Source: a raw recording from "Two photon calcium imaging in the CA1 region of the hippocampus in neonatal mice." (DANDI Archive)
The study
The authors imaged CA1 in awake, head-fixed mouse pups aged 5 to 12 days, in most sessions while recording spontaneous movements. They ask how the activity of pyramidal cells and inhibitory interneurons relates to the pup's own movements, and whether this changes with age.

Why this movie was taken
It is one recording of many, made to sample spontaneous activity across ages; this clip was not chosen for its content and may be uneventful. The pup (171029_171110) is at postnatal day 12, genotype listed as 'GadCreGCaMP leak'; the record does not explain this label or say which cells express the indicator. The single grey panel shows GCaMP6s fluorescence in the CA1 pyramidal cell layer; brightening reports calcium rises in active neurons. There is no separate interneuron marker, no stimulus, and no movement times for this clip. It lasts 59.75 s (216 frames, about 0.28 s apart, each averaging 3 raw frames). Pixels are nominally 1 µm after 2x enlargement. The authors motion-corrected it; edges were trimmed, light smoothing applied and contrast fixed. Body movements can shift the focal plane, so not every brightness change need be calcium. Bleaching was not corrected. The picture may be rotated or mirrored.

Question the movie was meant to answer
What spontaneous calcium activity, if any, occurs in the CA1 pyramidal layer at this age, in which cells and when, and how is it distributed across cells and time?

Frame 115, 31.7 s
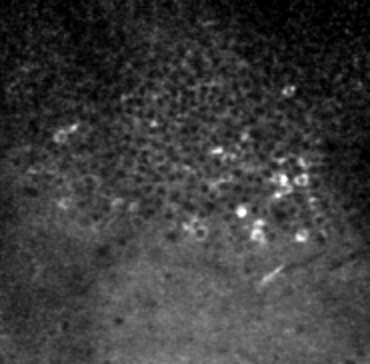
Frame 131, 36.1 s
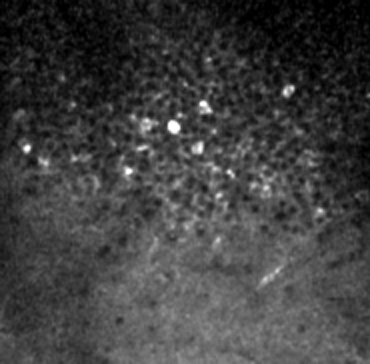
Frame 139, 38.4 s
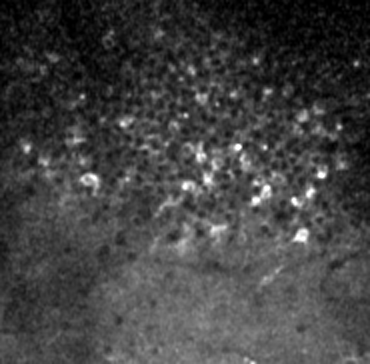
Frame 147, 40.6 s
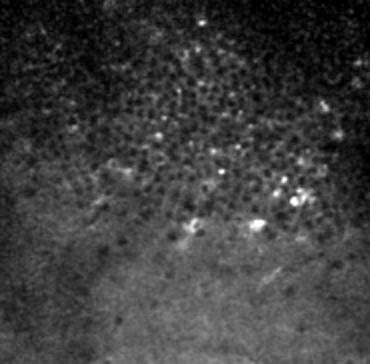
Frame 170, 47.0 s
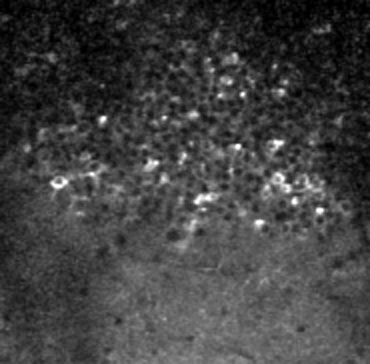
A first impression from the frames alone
One border neuron holds a slow, steady calcium ring through two lulls, each following a large burst. Seen: a ring around a dark nucleus persists from about 25.6 to 30-32 s after the 22.8 s burst, and the same site carries a ring from about 51 to 54.5 s after the 48.9 s burst, while most of the layer is dim. The notes describe both episodes but do not identify them as the same cell. Strong signals elsewhere halve in about a second, so several seconds of steady brightness needs continued entry or slow clearance. Inference: tonic firing during network silence, a depolarised plateau, or internal calcium release. Its place at the border is compatible with an interneuron but proves nothing.

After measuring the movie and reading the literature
A large border cell lights up in lulls
In one minute of recording from a 12-day-old mouse pup, a single unusually large hippocampal cell brightened slowly for five to six seconds in two of four quiet spells and never during its neighbours' bursts, but two episodes are too few to show that the link with quiet is more than chance.

The decisive tests are missing or unfavourable: there is no voltage, cell marker or movement record, and once the choice of this cell from 263 active regions is corrected for, its link with lulls is not significant (p 0.082 by lull preference, 0.72 by correlation). What follows is a well-measured case, not a rule.

The first reader was right that one cell is involved. At the lower border of the pyramidal layer the same soma forms a bright ring at about 25-32 s and 51-56 s; ring fits give an identical centre and radius. It is not an afterglow. In all 37 frames with strong layer activity the cell is near its floor. As two of the bursts subside it climbs over about three seconds to more than twice the floor, and each episode lasts 5-6 s at half height. Two other long lulls, at 7-9 s and 15-18 s, have no ring or only a brief one, so the count is 2 of 4.

Several measurements narrow the reading. Slow rises are uncommon but not unique: 14 of 176 other cells take three seconds or more. The fall takes 1.7 and 2.5 s to half, slower than the 1.4 s of the 90th percentile, so slow clearance may stretch the episodes. The first fall coincides with the layer's return; the second starts about two seconds before it.

Artefacts do not explain the signal. The measured sector faces away from the busy neighbour and ignores its transients; in-plane shifts stay under 1.5 px; neuropil texture is not special in the episodes; pixels are unsaturated. Averaging three frames cannot make five-second events. Excerpting one minute from a much longer recording could, however, make chance look like a pattern.

The ring is large, 6.0 px against a median of 4.0 in 62 ring-shaped cells. Size, border position and absence from bursts favour a GABAergic cell, but that is inference, as is sustained firing. A depolarised plateau or internal calcium release would look the same. Slow clearance of calcium loaded in the burst is excluded only as the cause of the rise.

No equivalent was found in five movies from other pups; the two regions that scored similarly in one P7 movie are a line and a spot, not somata. The passages read of the source paper give population inhibition and immobility-associated cells after P9, and no such cell. The nearest paper opened, PMC6261953, describes adult VIP long-range interneurons that are more active in quiet wakefulness and uncoupled from ripples. What is left as new is a single, unidentified P12 candidate. Tracing this soma through all 12,500 frames would show whether the pattern repeats.

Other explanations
1. Depolarised plateau or internal calcium release without tonic firing (about 0.25). For: smooth ramp, slow fall. Against: nothing here separates it from firing.
2. A neuron with ordinary long bursts that fell in lulls by chance (about 0.15). For: max-statistic p 0.082; 14 of 176 other cells rise in 3 s or more; ROIs at (276,193) and (276,174) stay bright 6-9 s. Against: absent from all bursts, both episodes long and in lulls.
3. Slow clearance or strong buffering prolonging a smaller input. It cannot explain the rise, since the cell is at floor in bursts, but may contribute to the 1.7-2.5 s fall.
4. Astrocyte or other non-neuronal cell (about 0.05). For: slow signal. Against: round soma with clear nucleus; the paper's indicator is hSyn-driven, though this pup's construct is unexplained.
5. Focus shift, drift or motion correction (<0.03). In-plane shifts all <1.5 px; texture is no more alike between episodes (0.78-0.81) than with ring-free times (0.77-0.85); nucleus visible throughout. A small axial shift cannot be excluded by itself.
6. Neighbour bleed-through or masking (<0.02): the sector ignores the neighbour's transients and is at floor in bursts.
7. Averaging or excerpting. Averaging 3 frames (0.28 s) cannot make 5-6 s episodes, and the single plane has no projection. The excerpt (648 of 12,500 raw frames) can make a chance coincidence look like a rule; this is a live limit.

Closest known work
PMC6261953 (nearest; opened in passages): adult CA1 VIP long-range projecting interneurons. Same: rare CA1 cells with larger somatic calcium in quiet wakefulness, not coupled to ripples; discusses theta-off cells that can fire tonically. Differs: adult, identified, defined by locomotion and theta. What is left as new is one unidentified P12 cell with multi-second ramps outside local bursts.
PMC9363116 (source; opened in passages): same preparation and age; population-level inhibition and immobility-associated cells, no such single cell.
PMC11501041 (opened in passages): adult CA1; inhibitory activity matches excitatory activity across states, opposite to this cell.
PMC6861217 (abstract only): evoked long plateau potentials in OLM interneurons, a possible mechanism.
Adult CCK basket cells inversely coupled to pyramidal activity: recalled only; searched for and not found, untested.

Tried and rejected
My earlier claims that the cell clears at a near-normal rate and that its falls coincide with resumption were dropped after like-for-like measurement. Whole-frame phase correlation gave an implausible +/-0.1 px and was replaced (first attempt failed). Ring-minus-surround rho of -0.59 was dropped because the surround brightens in bursts. Lull-preferring ROIs at (73,127) and (187,168) have ordinary sharp transients. A dark-hole depth proxy was uninformative. The rise to about 40 after 57.8 s is ignored because the surround rises too. Partial hits in other movies were rejected on inspection. Literature searches for neonatal off-burst interneurons found no match.

